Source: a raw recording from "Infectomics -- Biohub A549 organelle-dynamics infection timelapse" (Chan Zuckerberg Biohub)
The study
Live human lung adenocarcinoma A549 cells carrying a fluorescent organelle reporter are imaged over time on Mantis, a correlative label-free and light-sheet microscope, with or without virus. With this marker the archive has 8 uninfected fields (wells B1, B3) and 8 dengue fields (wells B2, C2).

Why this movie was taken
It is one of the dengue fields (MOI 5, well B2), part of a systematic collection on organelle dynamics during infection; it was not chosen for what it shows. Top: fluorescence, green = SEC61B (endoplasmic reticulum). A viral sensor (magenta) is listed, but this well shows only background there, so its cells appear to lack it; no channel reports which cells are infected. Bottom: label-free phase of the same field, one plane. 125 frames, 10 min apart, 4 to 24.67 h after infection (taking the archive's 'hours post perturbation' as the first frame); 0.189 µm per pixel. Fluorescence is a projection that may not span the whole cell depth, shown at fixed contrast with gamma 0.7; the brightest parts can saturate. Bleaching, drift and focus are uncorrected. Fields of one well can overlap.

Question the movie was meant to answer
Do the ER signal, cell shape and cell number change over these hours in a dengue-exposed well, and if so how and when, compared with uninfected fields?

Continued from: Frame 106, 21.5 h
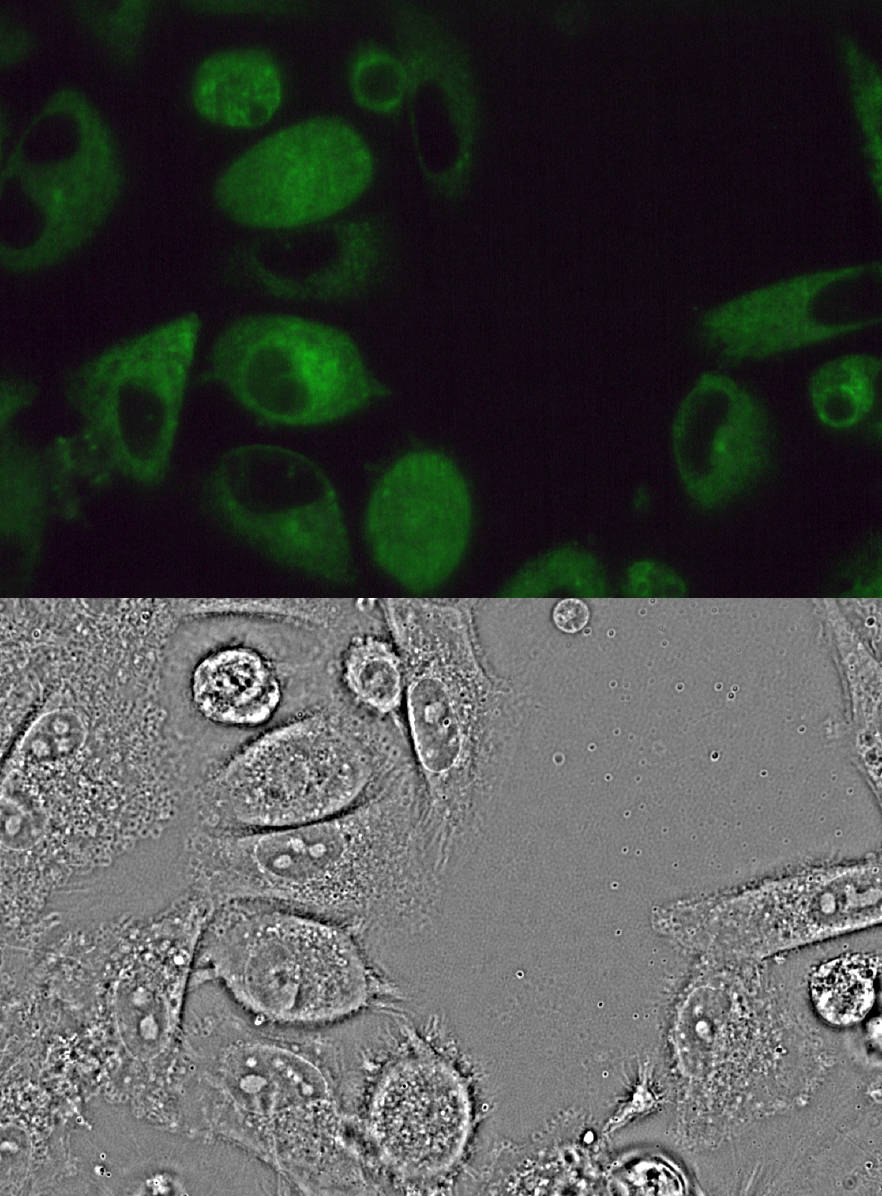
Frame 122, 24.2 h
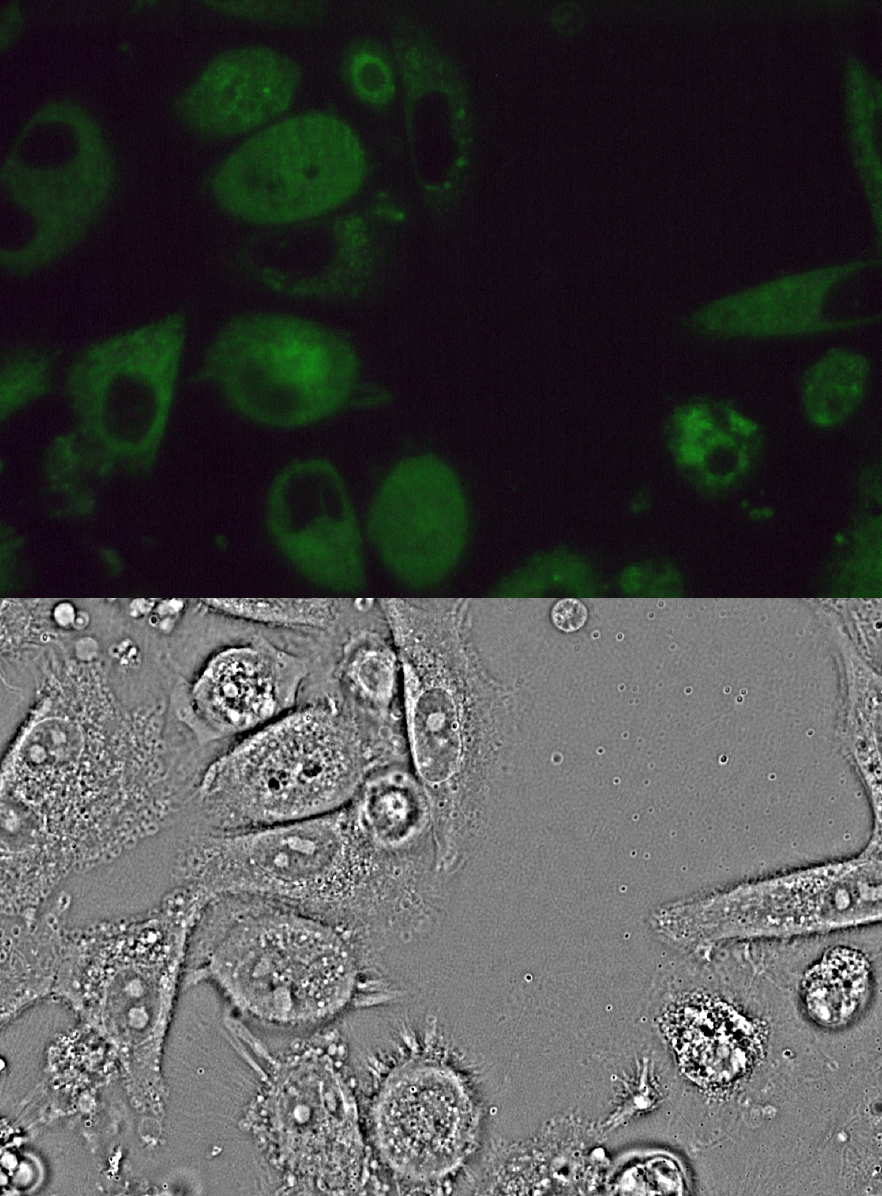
Death now takes the second daughter of the 14 h division, so both of its products have collapsed within eight hours of birth. This cell is still flat with a clear nucleus and nucleoli at 21.7 h and is covered in blebs by 21.8 h. SEC61B scatters among those bodies through 22.8 h, then concentrates in a compact granular ball by 23.3 h. Apoptotic contraction is likely, unconfirmed.

The upper ball changes again: from about 23.7 h smooth, featureless sheets stand out on opposite sides of it, and its SEC61B becomes broader and patchier by 24.2 h. They could be lamellae of a respreading cell, but its body stays packed with dark granules and shows no clear nucleus, so plasma membrane lifting away from a dying cell is at least as likely.

Its lower partner holds dark, fluid-like vacuoles again from 21.8 h, at least one excluding SEC61B, through macropinocytosis or stress vacuolation. The lower-left cell retracts mainly between 22.8 and 23.3 h, leaving fibres, and its nuclear envelope then folds. A rounded, strongly SEC61B-bearing body about 12 µm across drifts in at 21.7 h, crosses open substrate at 22.2 h and lodges between upper cells by 22.3 h; it is probably a detached dead cell from outside the field. Dengue remains only one possible cause.

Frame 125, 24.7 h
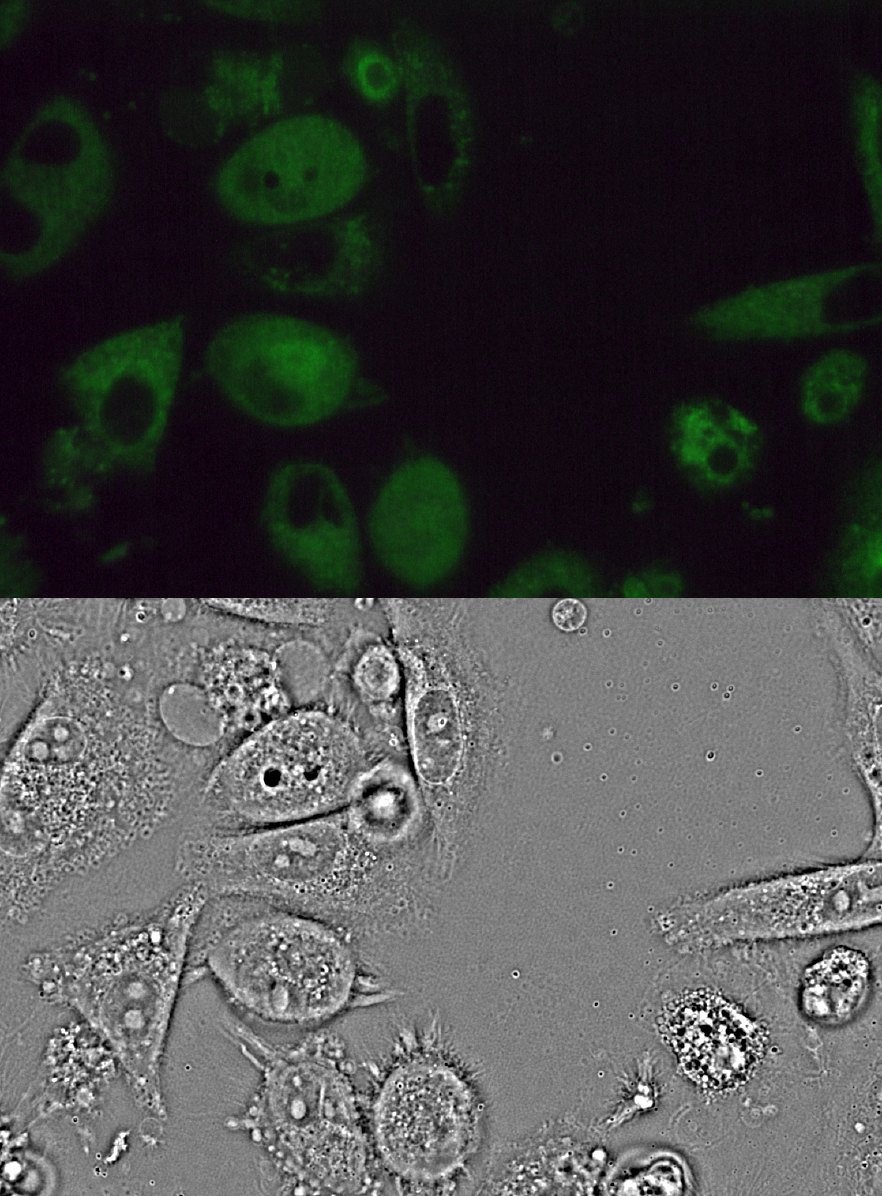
The upper cell's plasma membrane now balloons away from its body, so the cell is probably dying by membrane failure rather than respreading. At 24.3 h thin sheets still flank its granular body; by 24.5 h two smooth balloons bulge from opposite sides, and by 24.7 h they are rounder and pale in phase. Its body loses contrast while SEC61B becomes dim and patchy, with only a faint haze in the balloons. Swelling and dilution of cytoplasm beneath detached plasma membrane fit secondary necrosis, the lytic phase that apoptotic cells enter when nothing clears them [PMC5216131], although no permeability dye confirms rupture. A cell in an uninfected field passes through the same blebbing, compact ball and paired balloons, so this course needs no virus.

Its lower partner stays spread as its irregular vacuoles round into two sharp compartments excluding SEC61B, probably by fusion or swelling. At far left, a cell's margin withdraws from the field.

Across the movie, several cells round or fragment and one divides, while many survivors keep organised ER. Overall SEC61B dims about as much as in uninfected fields, as bleaching would produce. Attribution to dengue still needs an infection marker.

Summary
SEC61B marks the ER, the membrane on which dengue is known to translate and replicate its RNA. From 4 to about 12 h these A549 cells kept reticular ER, intact nuclear envelopes and mostly spread bodies while crawling and ruffling. One cell formed two vacuoles excluding SEC61B (7.2 to 7.8 h), probably by macropinocytosis. Dense ER masses beside nuclei formed, dispersed and re-formed (6 to 9.5 h in one cell, 15.7 to 21 h in another), so they behave as reversible organisation linked to polarity, not fixed viral factories. The vacuolated cell's ER coarsened from 11 h and partly refined again before it collapsed, blebbed and fragmented (13.3 to 14.5 h), probably by apoptosis; its fragments later drew into a ball. Its neighbour divided at about 14 h and rebuilt its nuclear envelopes, but both daughters collapsed, at 18.7 and 21.8 h. An upper cell collapsed at 18.8 h, shrank to a ball and ballooned by 24.5 h, fitting secondary necrosis. By 24.7 h several survivors had pulled in their margins, leaving retraction fibres and bare substrate, yet most kept enclosed nuclei.

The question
This movie answers it partly. Cell shape changes most clearly: mostly spread cells at 4.0 to 9.5 h give way to collapse from 13.3 h, more from 18.7 h, and widespread retraction by 24.7 h. Cell number has no clean trend, because one division, four probable deaths and traffic across the field edges overlap. ER signal dims progressively, but no more than slightly beyond the controls: by 24.7 h the brighter tenth of the fluorescence panel starts at about 25% of its 6 h level here and 28 to 32% in three uninfected fields, so bleaching explains most of it. ER structure changes strongly only in some cells, often around collapse. Uninfected fields also show late narrowing and death: two cells collapse in one (19.7 and about 24 h), one in another (24.3 h), and none clearly in the frames sampled from a third. This field's four deaths from 13.3 h are more and earlier, which is suggestive only, since the fields are few and share wells. In another dengue well, cells carrying the viral sensor gain nuclear signal from about 9.5 h and many die, so infection was probably under way in that well. In this movie no single death can be assigned to dengue.

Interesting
1. Vacuoles and survival. Vacuoles formed beside ruffles and lasted over five hours before their cell died; another cell held similar ones from 19 to 21 h and again from 21.8 h, and was still spread at 24.7 h. Uninfected cells carry similar dark vacuoles in phase from 4 h, one surviving for hours with them, so virus is not required and a link to death is speculative. Fluorescent dextran, an uptake inhibitor and survival scoring with and without virus would test it.

2. One death programme, different stages. Blebbing, compaction to a ball, then ballooning occurred in one cell here and in an uninfected cell; the other casualties here also compacted but had not ballooned. This probably reflects apoptosis running on to secondary necrosis rather than different deaths. A caspase reporter, permeability dye and caspase or necroptosis inhibitors, with a viral marker, would show whether dengue changes the timing or route.

3. Sister deaths. Both daughters of the 14 h division died, about 5 and 8 h after birth, while many undivided neighbours survived. One pair could be chance. Comparing sister fates with unrelated neighbours across infected and uninfected fields would show whether damage or infection is inherited.

